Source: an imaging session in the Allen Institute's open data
# Inhibitory neurons in visual cortex keep reporting a picture that has stopped changing

A motionless pattern ought to be a poor stimulus for the inhibitory neurons of visual cortex. Cortical responses adapt, and inhibitory cells are usually described as broadly tuned, more concerned with the overall level of activity than with the details of an image.

In this mouse they did something else. Each time a grating of black and white stripes was replaced, they gave the expected brief burst. They then settled into a pattern that identified the grating for as long as it stayed on the screen, half a minute and more. The pattern depended as much on where the stripes lay as on their orientation, and some cells took two or three seconds to join it. Halfway through the hour the mouse gave up its task, and the cells went on reporting the screen just as accurately.

## The circuit and the experiment

Inhibitory neurons of the upper cortex fall into several families, known from other work. Parvalbumin (PV) cells pool input from nearby excitatory neurons and inhibit their cell bodies. Somatostatin (SST) cells inhibit dendrites. VIP cells mainly inhibit other inhibitory cells. The cells of layer 1 sit among the axons that arrive from distant areas. Here all inhibitory families were targeted with the calcium indicator jGCaMP8s, so any assignment of a result to one family is a guess.

Eight planes of primary visual cortex, each 400 µm square and 40 to 310 µm deep, were imaged about 9.5 times a second in a 16-week-old male. They run from layer 1 to about the bottom of layer 2/3. Of 648 cell bodies, 462 lay clear of the image borders and had stable baselines, and these are the cells described. Below, "shallow" means 40–115 µm (180 cells) and "deep" means 245–310 µm (169 cells). Activity is given as the percentage rise in fluorescence over baseline (ΔF/F).

The mouse, head-fixed on a running disc, was in the first stage of learning to detect visual changes. A static grating stayed on the screen with no blank intervals. At unpredictable moments it turned by a right angle, and a prompt lick earned water. There were 294 changes, 18 of them with a free drop, and each grating stood for 7 to 64 s (median 9 s). In the published protocol the stripes are about 12 degrees of visual angle wide (Garrett et al., 2020, eLife).

Four gratings were used, at 0°, 90°, 180° and 270°. Gratings half a turn apart have the same orientation, so they presumably differ in where their dark and light stripes fall; the images themselves were not available. The task gave no reason to tell them apart.

For 33 minutes the mouse worked eagerly. It caught 109 of 123 changes with a median delay of 0.38 s, and licked at only 2 of 15 sham changes. It was also impulsive, spoiling 71% of its trials by licking early. Then it quit, answering 4 of the remaining 153 changes and ignoring 13 free drops of water. It had probably drunk enough.

## A standing grating leaves a standing pattern

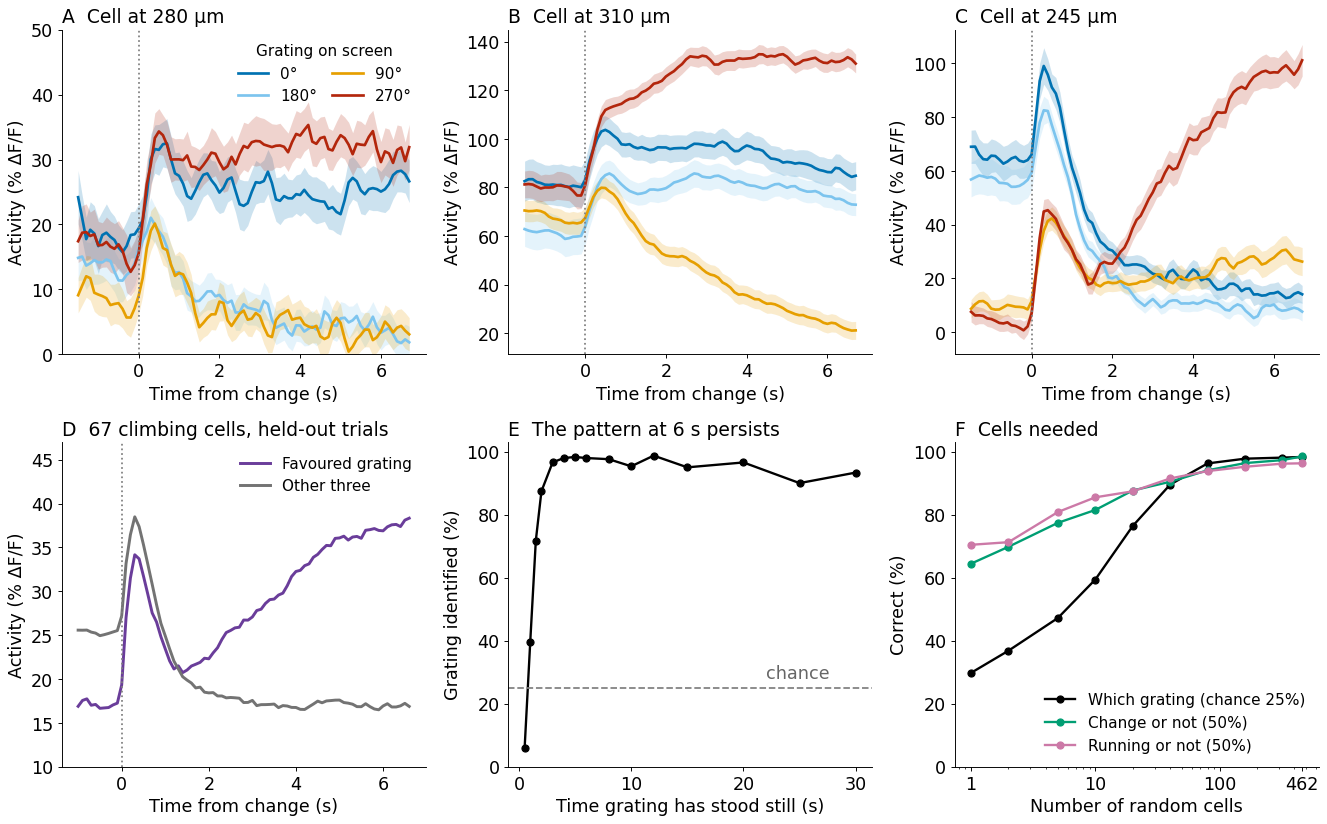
*A–C: three strongly selective cells, averaged by the grating that appeared at time zero; shading is standard error. D: cells whose fluorescence climbs during one grating. E: how well the pattern found at 6 s identifies the grating at other times. F: accuracy against number of cells.*

Between 3 and 6.5 s after a change, long after the burst, 331 of the 462 cells (72%) still differed in activity according to the grating on the screen, with running and slow drift allowed for. Shuffling the grating labels typically left none. Together the cells identified the grating on 98% of held-out trials, against a chance level of 25%.

The information was widely spread. Twenty cells drawn at random gave 76%, forty gave about 90% and eighty gave 96%. Deep cells were the better witnesses: forty of them reached 94%, and forty shallow cells 80%.

The pattern did not fade. The arrangement of activity present at 6 s still identified 57 of the 60 gratings that lasted 15 s, and 14 of the 15 that lasted 30 s. Most of these came while the mouse worked, because early licks postponed the change. The pattern also survived the hour. Its form in the working period identified 99% of gratings after the mouse had quit, and the reverse test gave 94%.

Movement and general arousal do not explain this. Running speed alone identified 26% of gratings, as did the mean activity of all cells. All 167 trials on which the mouse stood still were identified correctly. The surrounding mesh of labelled axons and dendrites, the neuropil, carried the information too, but the cell bodies still gave 98% after everything they shared with it was removed.

The likeliest source is a sustained input from the visual pathway, relayed by local excitatory cells. Small eye movements may keep that input fresh, and the eyes were not measured here. Whatever its source, the inhibition in this patch of cortex appears to stay shaped by the image for tens of seconds.

## Shifting the stripes matters as much as turning them

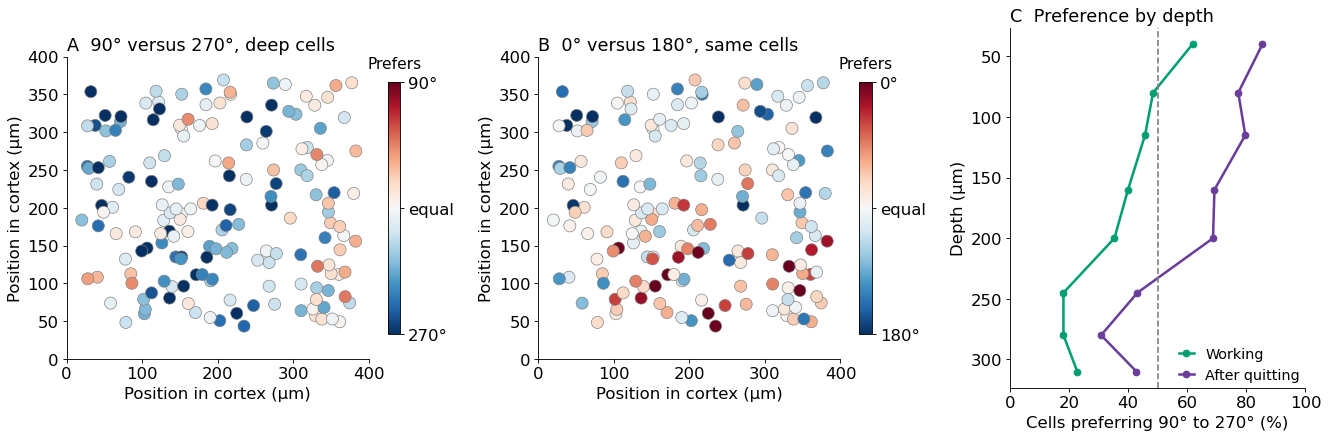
*A, B: deep cells seen from above, coloured by which of two same-orientation gratings drove them more at 3–6.5 s. C: preference within the 90°/270° pair at each depth.*

In their sustained activity, 284 cells (61%) distinguished two gratings of the same orientation: 242 (52%) separated 90° from 270°, and 142 (31%) separated 0° from 180°. The median difference among these cells was 10–12% ΔF/F. Any two perpendicular gratings were separated by a similar share, 42–50% of cells, and 164 cells (35%) preferred one orientation on average over both stripe positions. Sharing an orientation thus did not, overall, make two gratings look more alike to this population. The second example cell in the first figure was most active for 270° and least active for 90°, which a pure orientation detector would treat as the same stimulus.

These preferences were laid out across the cortex. Among deep cells, the preference between 90° and 270° changed along one axis of the field (rank correlation with position 0.32) and not along the other (0.01). The preference between 0° and 180° changed along the other axis (0.41) and hardly along the first (0.06). The two gradients crossed at close to a right angle. In the neuropil they were much smoother, with correlations of 0.81 and 0.85.

This is what the cortical map of visual space predicts. Neighbouring points in cortex view neighbouring points on the screen, so two perpendicular sets of stripes should print two perpendicular gradients. An inhibitory cell that sums its neighbours would tend to average away their mixed orientation preferences, while keeping what they share: their place in the image. Local biases for light or dark, which exist in mouse visual cortex (Tring et al., 2022, Nature Communications), could add to this.

The map is a loose one. Adjacent cells often disagreed, and shallow cells showed only the first gradient, weakly (0.17). Both deep gradients held among the brightest cells, which stray neuropil light affects least. But removing all signal shared with the neuropil left the first undetectable and the second at about 0.2. That test also removes real shared input, so the map is firmer for the local tissue than for single cells.

## Deep cells favour one grating, and shallow cells lean the other way

Cells stacked above one another should view the same part of the screen, yet their preferences changed with depth. Among cells that separated 90° from 270°, shallow cells favoured 90° by 62 to 21. Deep cells favoured 270° by 88 to 22. Counting every cell, 70% of shallow cells and 28% of deep cells leaned towards 90°. None of 1,000 label shuffles produced so large a gap.

The gap was present in raw fluorescence, so neuropil correction did not create it. The neuropil showed it too, but it held among the brightest cells. Shallow cells' preferences were unrelated to those of the nearest deep cell imaged at the same instant, which argues against leakage between planes. The gap appeared both while the mouse worked (52% against 20%) and afterwards (81% against 39%). The deep bias and the depth gradient are thus more secure than the shallow majority, which was clear only in the second period, when the mouse was mostly still.

One guess is that deep cells, perhaps SST cells, follow the local visual drive and suppress VIP and layer 1 cells above them. Mutual inhibition between SST and VIP cells is well established. Two observations count against a simple mirror image, however. The 0°/180° pair showed no overall shift with depth, and the shallow cells' sideways gradient for 90° against 270° ran the same way as the deep one. Different depths might instead weight light, dark and edges differently.

## Some cells dip and then rebound, and the last grating lingers

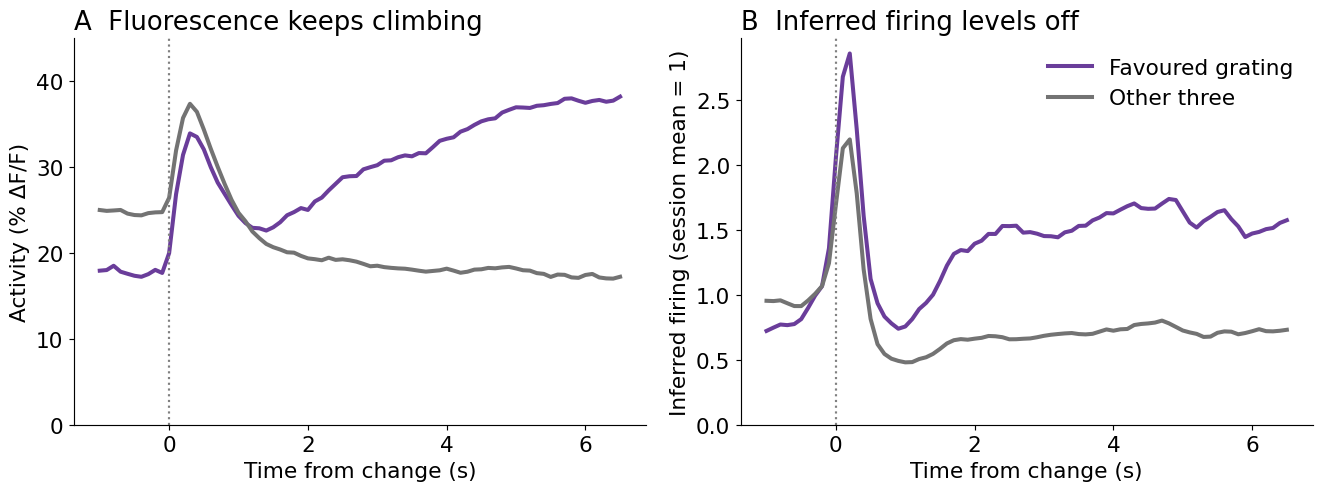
*Cells whose fluorescence climbs, on trials not used to pick them. A: fluorescence. B: firing inferred from it, smoothed over 0.3 s.*

In about one cell in seven (67), fluorescence climbed while the favoured grating stood still; in about as many it fell. The climbing cells met that grating with a burst to 33% ΔF/F and fell back to 21% at about 1.4 s. They then rose to 37% by 6 s. For the other three gratings they settled at 17%. The third example cell in the first figure rose from about 20% to about 100% in front of an unchanging screen.

Calcium accumulates during steady firing, and this probably explains most of the late climb. The cells' inferred firing dipped about a second after the change, rebounded by roughly 80% within the next two seconds and then held at twice its level for the other gratings. Between 2.5 and 6 s their fluorescence signal grew by a third, but their inferred firing by only about 5%. In just a dozen of them did firing clearly keep rising.

The usual sequence in these cells was therefore a burst, a dip and a delayed plateau specific to the image. Inhibition recruited by the burst could hold the plateau back, or facilitating excitatory synapses could take time to build it; both are guesses. The few cells that kept rising recall the gradual sensitization reported in PV, VIP and some SST cells viewing drifting gratings (Heintz et al., 2022, Nature Communications).

The population also kept a trace of the past. Six seconds after a change, it revealed which of the two possible gratings had come before on 70% of trials. Shuffles gave 49%, and the upcoming grating, which the cells could not know, gave 44%. Leftover calcium alone would resemble the cells' standing preferences, and by then the trace did not. It was weaker in inferred firing (60%). Slow recovery from adaptation could explain it without any active memory.

## A change recruits most cells, the deep ones most sharply

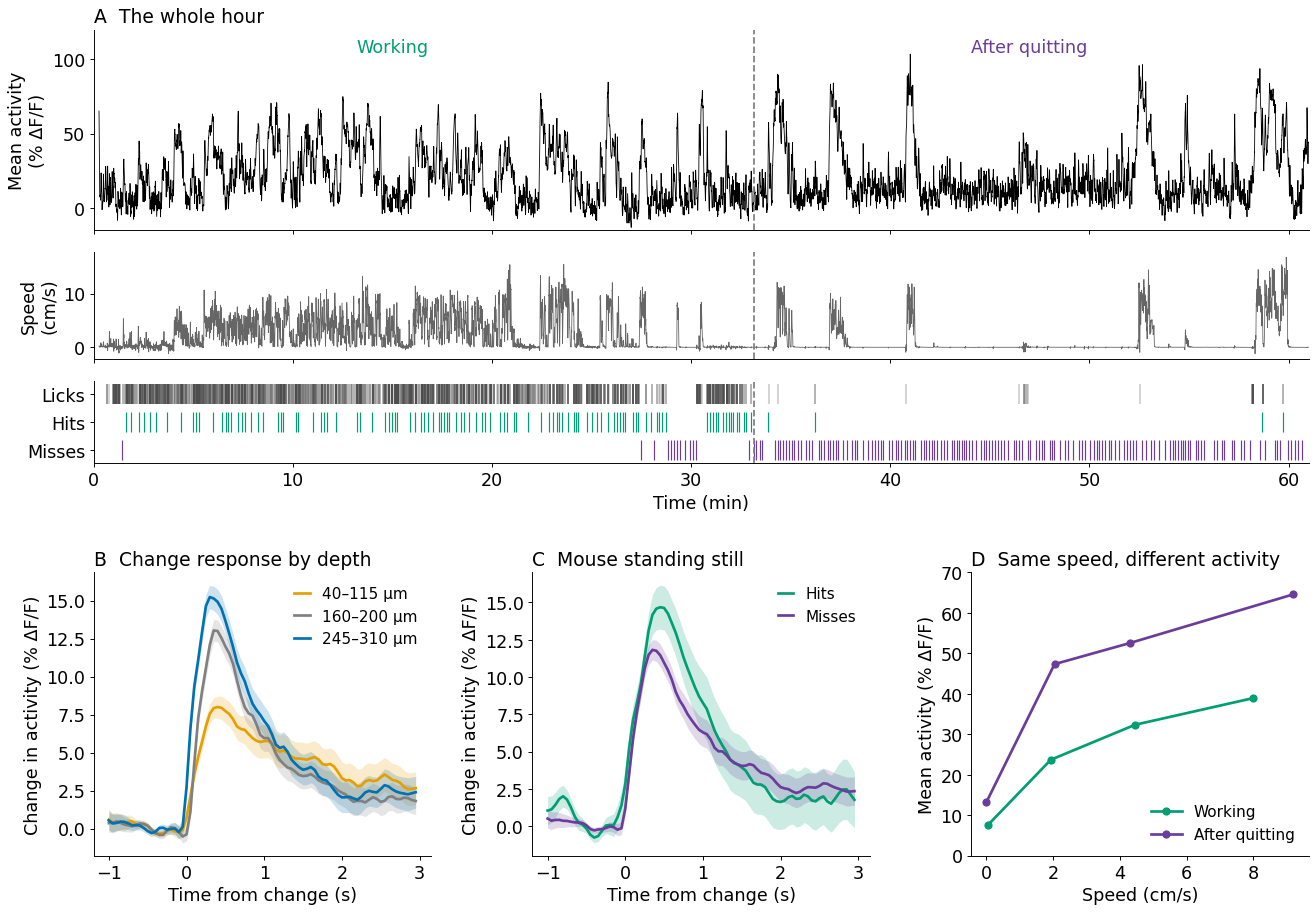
*A: mean activity of all cells, running and task performance; the dashed line marks quitting. B: responses to ignored changes while the mouse stood still. C: answered changes (hits) and ignored ones (misses). D: activity at matched speeds.*

A change raised activity in 387 cells (84%) and lowered it in 12. The burst began within one imaging frame and peaked at 0.3–0.4 s. Sham changes produced nothing. Two-thirds of the excited cells responded reliably to each of the four gratings, so the burst is a broad signal that something has happened. It was not blind to content, though. The first half second of activity identified the new grating on 88% of trials, against the 50% available from knowing the old one.

Depth again mattered. The burst recruited 72% of shallow cells and 93% of deep cells, with median sizes of 4% and 11% ΔF/F. In the still mouse the deep response had fallen to half its peak by 0.9 s, whereas the shallow response took 1.9 s, largely because a similar slow tail followed a smaller peak. The sharp deep burst may reflect feedforward drive to PV cells near the input layer.

Single cells were noisy witnesses. On a typical change only 17% of cells stood out from their own background fluctuations, where chance would give 5%. Just 16 cells did so on more than half of changes, and 22% of the cells supplied half of the summed response. Over the hour, the median cell produced about two large calcium transients a minute, each lasting about 1.7 s. Imaging noise hides smaller events, so these counts are lower bounds. Pooling made up for the noise: forty random cells told a change from a moment without one 90% of the time.

## The burst does not need the mouse to care

The population detected 96% of the changes that the mouse answered and 98% of those it ignored. It mistook none of the 38 sham changes for real ones.

Averaged over everything, the burst was actually smaller on hits than on misses, 8.0% against 10.3% ΔF/F. Movement probably accounts for this. A running mouse braked to drink, and falling running-related activity would subtract from the visual response. With the mouse standing still the order reversed, to 11.9% on 33 hits and 9.7% on 132 misses, a difference within chance (p = 0.09). A modest boost from engagement remains possible. In the still mouse the burst also showed no decline with time, although most such trials came after the first twenty minutes.

When this mouse stopped responding, the evidence was still available in its visual cortex. The failure most likely lay downstream, in motivation or in the link from seeing to licking.

## Running lifts most cells, and reward brings no general surge

The largest signal in these cells was not visual. One shared fluctuation, with the same sign in 97% of cells, accounted for 39% of second-to-second variance and followed running. Activity rose with speed in 80% of cells and fell in 3%. Ten random cells told running from rest about 85% of the time. This agrees with reports that PV, SST and VIP cells all become more active with locomotion during visual stimulation (Pakan et al., 2016, eLife).

Speed was not the whole cause. At 3–6 cm/s, mean activity was 32% ΔF/F while the mouse worked and 53% in the six isolated bouts after it quit. At rest the values were 8% and 13%. The difference also appeared in raw fluorescence. In both periods activity was highest early in a bout. A plausible reading is that the cells follow surges of arousal, carried by acetylcholine or noradrenaline, and that a sudden bout after long rest involves a bigger surge than routine trotting. Engagement, running history and elapsed time cannot be separated in one session.

Reward did not produce a general surge. Two to four seconds after a rewarded lick, mean activity was 3 percentage points below its earlier level. After a premature, unrewarded lick it was 3 points above. But this dip went with braking to drink. With the preceding seconds of running allowed for, the gap shrank to about a point or less. When the mouse stood still throughout, activity barely moved after either 32 rewarded licks (−0.6 points) or 42 premature ones (0.0).

Single cells did differ between the two kinds of lick. With braking allowed for, about one in seven was less active after reward and about as many were more active, with excitation prevailing in the shallowest plane. Rewarded licks also came with a visual change and longer licking, so these cells need not be signalling the water. Other work finds that reward activates most VIP cells across the cortex during early learning (Szadai et al., 2022, eLife). Such a response did not dominate this mixed population.

## What one session can say

These results come from one patch of cortex in one mouse on one day, and they cannot show whether training created any of them. Cells lying directly above one another had nearly independent fast fluctuations, so double counting is unlikely. Cells at the image borders often brightened or vanished over tens of minutes, probably because the tissue drifted, and were set aside.

Within those limits, the same inhibitory population carried three messages at once: a shared level that tracked the animal's state, a burst of a second or less that marked each change, and a lasting cell-by-cell pattern that described the image. The task asked only about changes. The lasting pattern, including stripe positions that earned nothing, was there whether the mouse was working or not.

